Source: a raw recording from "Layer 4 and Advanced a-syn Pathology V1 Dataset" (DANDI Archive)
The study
Alpha-synuclein preformed fibrils, which seed Lewy-like aggregates, were injected into mouse primary visual cortex (V1), and neuronal calcium was imaged there in vivo: layer 4 at 3-6 months after injection, and another mouse line at a more advanced stage. The file does not say whether this mouse got fibrils or was a control.

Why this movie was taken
It is one of many recordings collected to follow V1 activity, not chosen for its content, and may be uneventful. A live Scnn1a-Cre:GCaMP8s mouse is imaged by two-photon microscopy 3 months after injection, in a run labelled DG (read as drifting gratings; stimulus times not stored). GCaMP8s, mainly in layer 4 excitatory neurons, brightens when they fire; it does not label aggregates. Left: fluorescence, fixed contrast. Right: same field, rise above each pixel's 30th percentile in this clip, black 0% to white +82%, extra smoothing, dim pixels damped; fine speckle is noise, embossed edges are tissue motion. The clip covers 0-59.6 s, 150 frames about 0.4 s apart, each averaging four raw 10 Hz frames, so faster events are blurred. It is an excerpt (raw frames 494-1093 of 1500), rigidly aligned; bleaching is uncorrected. Spatial scale not recorded; orientation may be rotated or mirrored.

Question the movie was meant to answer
Which labelled cells, if any, change in calcium signal during the visual stimulation run, when, and are any changes shared between cells?

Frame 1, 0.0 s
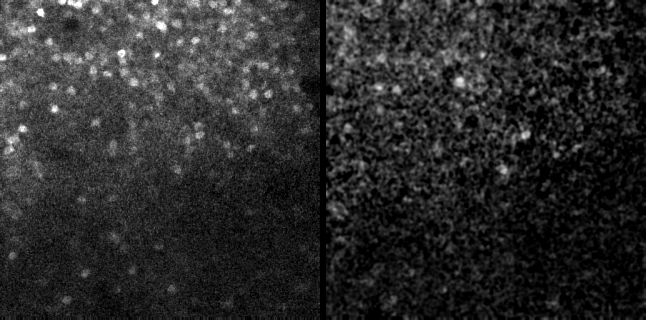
Layer 4 excitatory neurons of mouse V1 receive thalamic input from the visual pathway and pass it to the other cortical layers, while local recurrent excitation and inhibition shape their responses. When such a neuron spikes, voltage-gated channels admit calcium, which GCaMP8s binds and brightens, so somatic fluorescence stands in for recent firing. Drifting gratings normally drive cells according to their preferred orientation and direction, and mouse V1 mixes these preferences among neighbours, so a given grating should recruit scattered cells. The study asks whether alpha-synuclein seeding alters this activity; whether this mouse was seeded is unknown, and aggregates are not visible here.

Many labelled somata crowd one side of the field, within a hazy background probably contributed by dendrites and axons, and they thin out toward the other side. That gradient may reflect a tilted imaging plane leaving layer 4, uneven expression or uneven illumination. Brightness at rest mixes indicator level with calcium, so the brightest somata need not be the most active. Relative to their own baselines, only a handful of separated neurons stand clearly above the noise, including a pair of near neighbours, with a weak diffuse rise around the densest cells. The population is therefore sparsely active as the excerpt opens, mid-run, with the stimulus state unknown.

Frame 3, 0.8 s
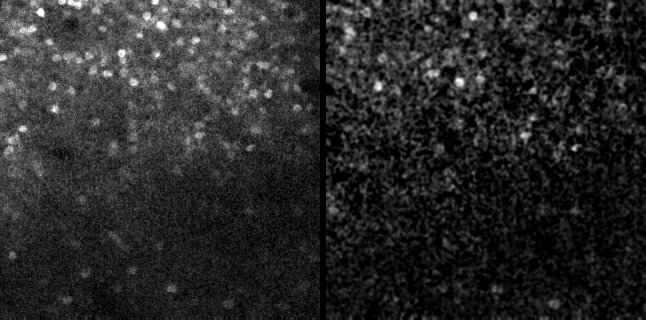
Activity turns over among individual layer 4 neurons while a few keep signalling, so the population is not rising or falling as one. The neuron that was strongest at the start stays elevated through 0.8 s and is brighter from 0.4 s on. In other work GCaMP8s signals from brief firing fade within several hundred milliseconds, so this cell is probably still spiking rather than just clearing calcium. The pair of near neighbours separates: one climbs by 0.8 s while the other sinks toward baseline, as expected if they differ in tuning or local input. A small group between this pair and the persistent neuron rises at 0.4 s and stays up, and a soma in the densest region comes up only at 0.8 s. An isolated cell near the sparse zone has already faded by 0.4 s.

The diffuse rise around the dense cells also weakens, perhaps from less neuropil activity. Some faint somata change shape or sharpness, so slight focal movement could explain the weakest changes. Without stimulus times, a grating response and spontaneous firing cannot be told apart.

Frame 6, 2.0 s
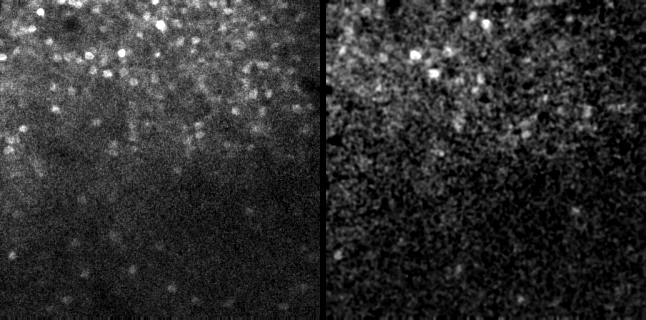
Firing passes to a different set of layer 4 neurons, and toward the end a weak shared rise joins the cell-by-cell turnover. The two neurons that dominated at 0.8 s decline over the next 0.4-0.8 s, as expected if spiking stops or slows and calcium is cleared. The small group between them brightens sharply at 1.2 s, mainly at one soma, and stays high through 2.0 s, so firing there probably continues. A cell beside the fading persistent neuron peaks around 1.2-1.6 s, then weakens, so these neighbours hand over rather than fire in step. At 2.0 s a soma near the sustained one and another deep in the dense region jump together from little signal to among the strongest.

The haze among the dense cells strengthens by 1.6-2.0 s, perhaps as many dendrites and axons receive common input, though slight focal drift could contribute. Staggered onsets suggest differently tuned or independently driven cells; a grating onset or change at 2.0 s is possible but untestable here.

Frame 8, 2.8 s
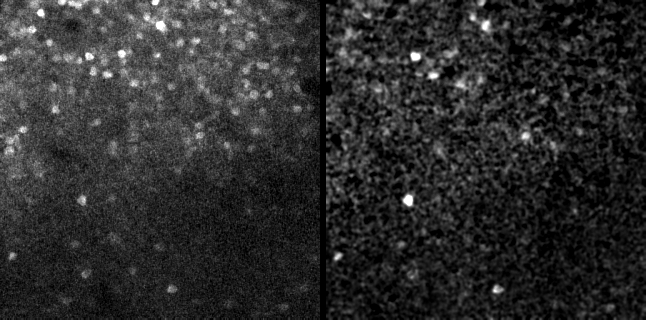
Firing now reaches layer 4 neurons in the sparsely labelled zone as the shared rise among the dense cells peaks and then subsides. One sparse-zone soma, silent through 2.4 s, jumps by 2.8 s to the strongest signal in the field, and a second, well separated from it, rises clearly over the same step to about two thirds of that height. Onset within one averaged frame fits GCaMP8s reporting a fresh burst of spikes. Focal drift is unlikely for either, since nearby cells do not brighten alike and the tissue stays aligned.

The two dense-region neurons leading at 2.0 s remain high, suggesting continued spiking, the second a little weaker by 2.8 s. Meanwhile the haze climbs to its peak at 2.4 s and falls by 2.8 s, so the diffuse signal and these new somatic responses are not locked together. Perhaps broad input ebbs while selected cells are driven. The paired onset could reflect shared visual drive or coincidence; one occurrence cannot decide.

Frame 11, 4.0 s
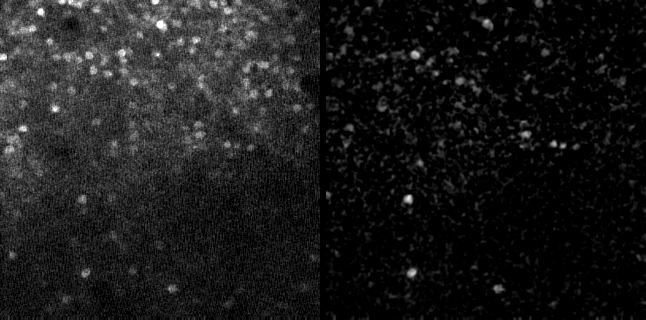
Layer 4 activity shifts to another cell in the sparse zone as most of the neurons recruited earlier quiet down. The sparse-zone soma that jumped at 2.8 s holds its full signal through 3.6 s and is weaker but still clearly elevated at 4.0 s, so it probably kept spiking for about a second before slowing. The second, well-separated cell stays high through 3.6 s, then drops. A third cell there, barely raised at 2.8 s, climbs at 3.2 s, peaks at 3.6 s and starts to fall by 4.0 s. Its later peak argues against one shared input driving all three in step; different tuning or local recurrent drive could stagger them.

In the dense region, one of the two leading neurons drops back by 3.2 s and the other fades slowly. The neuron that led at the start fires again, peaking at 3.2 s after a trough near 2.0 s, so it has separate bouts. Weak signals also appear in a short row near the edge of the dense zone. The diffuse signal falls sharply by 4.0 s, even where cells are few, so reduced neuropil activity cannot be separated from an imaging change.

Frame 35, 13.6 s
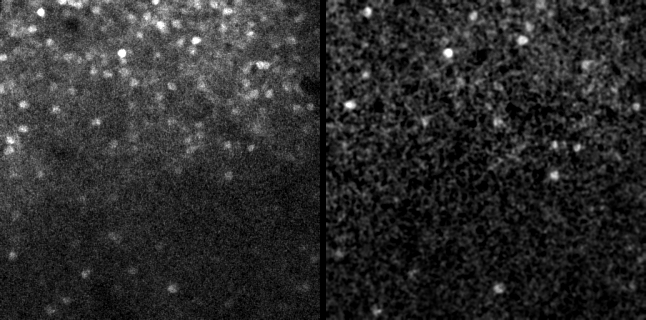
Layer 4 activity passes through several overlapping groups of neurons while the diffuse signal swings up and down about every 4 s. It is low near 4-4.8 s, peaks near 6.4 s, sinks by 8.8 s and peaks again around 10.4-11.2 s, in the sparse zone too. Such regularity could mean neuropil following repeated stimuli, since V1 neuropil responds strongly and reliably to gratings in other work (PMC5519560); shared movement or blood-flow effects remain possible.

Single cells keep their own timing. Around 6 s several dense-zone cells rise together and most fade within about 1.5 s, but one near the field's border stays raised for about 5 s, probably by sustained firing. A sparse-zone soma already active at 4.0 s is strongly raised again from 10.0 to 12.0 s, then falls back by 13.6 s as calcium clears. Three cells in the row at the dense zone's edge are bright together at 11.2-11.6 s, two having started to climb by 10.8 s; one drops by 12.0 s.

Between 12.0 and 12.8 s two separated dense-region somata jump and then stay high; one had fired briefly at 6.4 s. Another dense-zone cell strengthens by 13.6 s, when a soma just beyond the row also appears. Differently tuned groups recruited by successive stimuli would fit, as would spontaneous firing.

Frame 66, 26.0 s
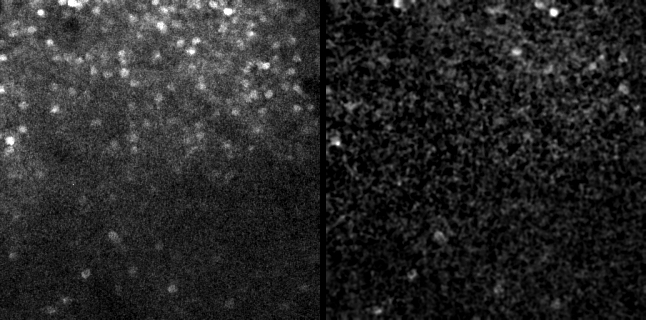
Layer 4 firing moves through new sets of neurons, and the widest joint recruitment so far comes at 20.8-22.4 s. First, a cell in the edge row stays raised until about 18 s, and of the two dense-region somata that dominated at 13.6 s one fades by 16.4 s and the other by 18.4 s. A dense-zone cell then jumps at 17.6 s and lasts to 21.2 s, probably by sustained firing. Around 21-22 s roughly ten cells in both zones rise within about 1.5 s, which suggests a shared drive, yet they decay at different rates: one dense-zone neuron fades by about 25 s while another climbs from 22.0 s and is still near its peak at 26.0 s.

One of the 13.6 s pair returns at 22.4-24.4 s. Its close neighbour brightens at 22.4 s, drops, and returns strongly at 25.2-26.0 s, so proximity does not lock their activity together. At 23.2-23.6 s a cell in the edge row and the soma just beyond it, both active at 13.6 s, are raised again. Two sparse-zone cells peak separately, at 22.0 and 23.6 s, and by 26.0 s a soma at the dense zone's flank jumps.

The diffuse signal sinks at 16.4, 20.0 and 24.0-24.8 s, even where cells are few. This keeps the roughly 4 s spacing, which a chance imaging fault would not readily explain.

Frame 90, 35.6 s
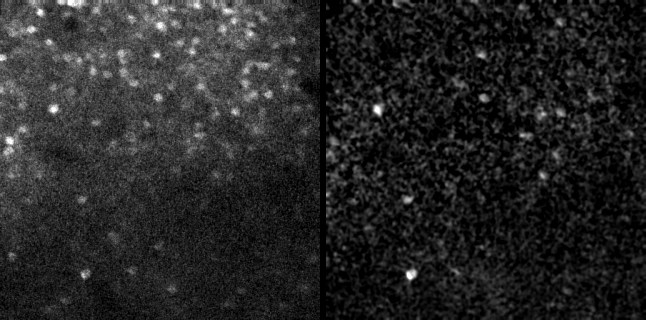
Layer 4 firing has moved to yet another set, and several neurons now show separate bouts rather than one lasting response. The dense-zone neuron still strong at 26.0 s fades by about 30 s and the flank soma soon after, while two other dense-zone cells take over, one jumping at 28.4 s and one building from 27.2 to 30.8 s. That second cell and a margin soma that jumps only at 31.2-31.6 s are strongest at 31.6 s; both fall at 32.0-32.4 s. The first is then modestly raised again from 33.2 s, and the margin soma largely returns to baseline.

Another margin cell, raised from 28.4 to 32.0 s, drops out at 32.4 s and peaks again at 34.0 s. Two close neighbours stay modestly raised but one is usually stronger, so they may share input without firing in step. The flank soma returns from 33.6 to 34.4 s.

By 35.2-35.6 s a dense-zone neuron, active at 31.6 s and quiet between, returns strongly, almost exactly one diffuse cycle later. Two sparse-zone cells join at about 35 and 35.6 s. Repeated stimuli would fit such returns, though spontaneous bouts could also produce them. The diffuse signal sinks at 32.0-32.8 s throughout the field, but the somata fall relative to their surroundings, so their drop reflects the cells themselves.

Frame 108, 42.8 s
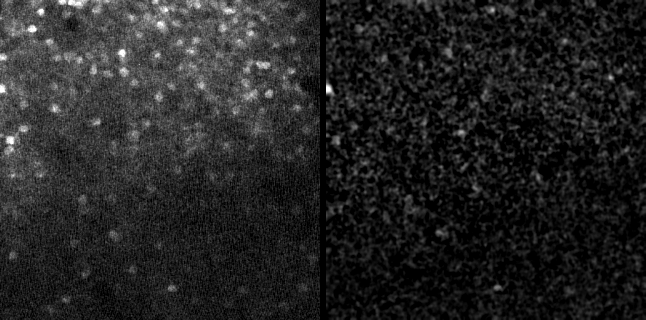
Layer 4 firing passes from a sparse-zone group to two separated dense-zone neurons, then quiets before a different set appears. Sparse-zone cells lead first, two peaking in turn at 37.2 and 37.6 s. By 38.4-38.8 s several more there are raised together with a dense-zone soma that jumps at 38.4 s, largely different from the cells active at 35.6 s, and most weaken from 39.2 s. One of two close neighbours dominates at 38.4-39.2 s while its partner stays at baseline, again showing partly independent firing.

The two dense-zone neurons, both raised at 35.6 s, brighten at 39.2 s, stay up at 40.0 s and fade to near baseline by 41.2 s. Their repeated overlap suggests shared drive, and one has now peaked at 31.6, 35.6 and 39.6 s, at the spacing of the diffuse cycle. The diffuse signal collapses at 40.0-40.8 s throughout the field, yet both cells also fall relative to their surroundings, so their firing probably did end.

From 41.2 s a soma cut by the field's border, weakly raised since about 37 s, climbs to become the strongest by 42.0 s and persists; motion there could contribute. A sparse-zone cell active at 37.6-38.8 s returns, then weakens. The diffuse dense-zone rise peaks at 42.0 s and eases, perhaps another wave of common neuropil input.

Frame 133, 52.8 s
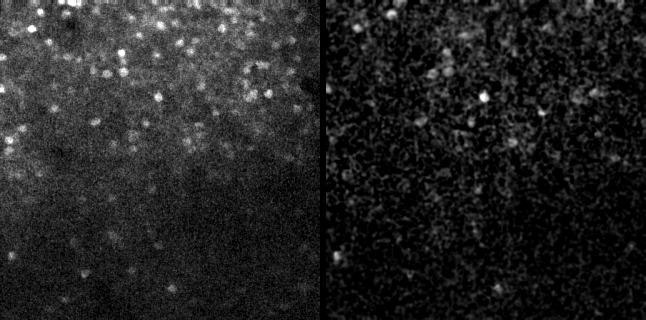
Layer 4 firing again passes between neurons, but a small dense-zone core now outlasts the turnover. After a field-wide dip at 44.4 s, a soma at the dense zone's inner margin and a sparse-zone soma jump together by 45.6 s; the second fades by about 47 s and the first by 48.8 s, while the border soma stays raised throughout. A different inner-margin soma then leads at 48.8 s and fades within about 1-2 s, as expected if spiking slows and calcium clears.

As the diffuse signal recovers from its 48.8 s trough, many cells rise at 49.2-50.8 s. One dense-zone neuron jumps at 49.2 s and declines gradually by 52.8 s. A third neuron jumps between 49.6 and 50.4 s, eases around 51.2-51.6 s, then strengthens again, suggesting continued or renewed spiking; a fourth joins at 51.2 s and persists. Two neighbours beside the first of these, weakly raised together around 47.2-47.6 s, rise together at 50.4 s and again at 52.8 s, which fits shared drive. By contrast, one sparse-zone soma peaks at 51.2 s and another at 52.0 s, so responses there remain staggered.

The background weakens by 52.0 s while the core stays raised, so an imaging change alone cannot explain those cells' activity. Grating responses and spontaneous bouts both remain possible.

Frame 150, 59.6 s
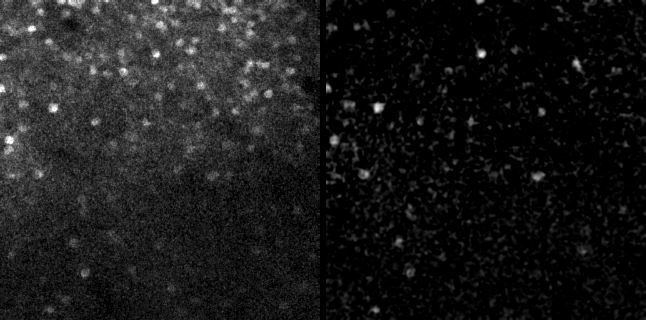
Layer 4 firing hands over once more, and the excerpt ends with a scattered set of neurons active. The core neuron leading at 52.8 s climbs further to a peak at 54.0 s, is weaker by 55.2 s and near baseline by 56.8 s. Alongside it another dense-zone soma jumps at 53.6 s, is among the strongest until 55.6 s and fades by about 57 s, so sustained firing is not limited to one cell. A third dense-zone soma and a distant sparse-zone soma are strongly raised together from 55.6 to 57.2 s, then fade. Only the dense-zone one returns strongly at 59.6 s, so any common drive does not bind them.

Three close cells brighten together at 56.8 s and subside; one end of this group rises again by 59.2 s. Two other dense-zone somata climb together to 57.6 s, then separate: one fades while the other strengthens by 58.8-59.6 s. The latter stays visible through the field-wide collapse at 58.0-58.4 s, which supports real firing.

Across the clip, somatic activity is sparse and staggered, with brief sharing in small groups, over a diffuse signal that cycles about every 4 s. Grating presentations would explain that rhythm best, but which cells they drove cannot be settled without stimulus times, and no effect of alpha-synuclein can be inferred.

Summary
Layer 4 excitatory neurons receive thalamic visual input and shape it through local circuits. GCaMP8s brightens when spikes admit calcium. Throughout this minute, somatic firing was sparse and passed between scattered neurons rather than rising across the population, while a diffuse signal rose and fell about every 4 s.

Dense-zone cells dominated at 0-2.0 s, and sparse-zone cells joined at 2.8-4.0 s. A dense-zone group fired near 6 s. A row of cells was bright together at 11.2-11.6 s, then two separated dense-zone neurons jumped at 12.0-12.8 s and stayed high through 13.6 s. The widest joint recruitment before the last quarter, roughly ten cells in both zones, came at 20.8-22.4 s. Largely new sets followed to 35.6 s, with some cells returning. A sparse-zone group was raised at 37-39 s, a border soma from 41.2 s, and a margin and a sparse-zone soma together at 45.6 s. Many cells rose at 49.2-50.8 s; a small core persisted to about 55 s, joined by another strong soma at 53.6-55.6 s, then scattered cells fired until 59.6 s.

The regular diffuse cycle fits neuropil following grating presentations. Cells tuned to different gratings would explain the staggered firing, though spontaneous bouts are probably mixed in.

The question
The movie answers this partly. It clearly shows that individual labelled somata change, and when. Examples are the sparse-zone soma at 2.8 s, the two dense-zone neurons at 13.6 s, the border soma at 42.0-42.8 s and the dense-zone somata at 59.6 s, each bright while most neighbours are not.

Some changes are shared: the row at 11.2-11.6 s, the group at 20.8-22.4 s, a neighbouring pair near 47.4, 50.4 and 52.8 s, and three close cells at 56.8 s. Sharing among somata is brief and often breaks down. The most widely shared change is the diffuse 4 s cycle, about 9% from trough to peak on average and present in both zones. Somatic onsets lean only weakly toward its rising half and peak (about 170 onsets after local background removal).

Without stimulus times, the movie cannot show which cells the gratings drove, nor any effect of alpha-synuclein.

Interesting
1. The diffuse signal cycles every 4.0 s (troughs near 4, 8.8, 12.4, 16.4, 20, 24, 32, 40, 44.4 and 48.8 s, less regular later), with a weaker 8 s component that deepens some troughs. The same 4 s rhythm appears in four other grating runs from this dataset, including three other mice, but not in a spontaneous run of this mouse. I am therefore fairly confident that it follows stimulus presentations. Its size scales with local fluorescence rather than adding equally everywhere, which argues against simple screen-light leakage, and V1 neuropil responds reliably to gratings in other work (PMC5519560). Stimulus-locked movement or blood flow could still contribute. Stimulus logs and a blank-screen run would test this.

2. Some neurons may be locked to that cycle. One dense-zone neuron peaks at 31.6, 35.6, 39.6 and 55.6 s and is rising again at 59.6 s, always at the same point of a 4 s cycle, and a sparse-zone neuron peaks at 3.6, 11.6, 23.6 and 35.6 s but also off-cycle. Skipped cycles would fit a cell answering only its preferred gratings. These are picked examples, so my confidence is moderate. Other cells have bouts of different lengths: one dense-zone neuron lasts about 1 s near 6.4 s, about 4 s from 12.4 s, and 3-4 s with a weak tail from 49.2 s. Tuning curves from the stimulus logs, with running and pupil records, compared between fibril and control mice, would test whether bouts reflect preference, state or altered excitability.

3. Close neighbours trade activity (22.4-26.0 s, 38.4-39.2 s), while small groups sometimes fire together. This may reflect mixed tuning with partly shared input; in other work neighbours in mouse V1 are only weakly alike in tuning (PMC4974656). My confidence is moderate, since few events were seen. Trial-by-trial correlations after neuropil correction and tuning maps would test it.

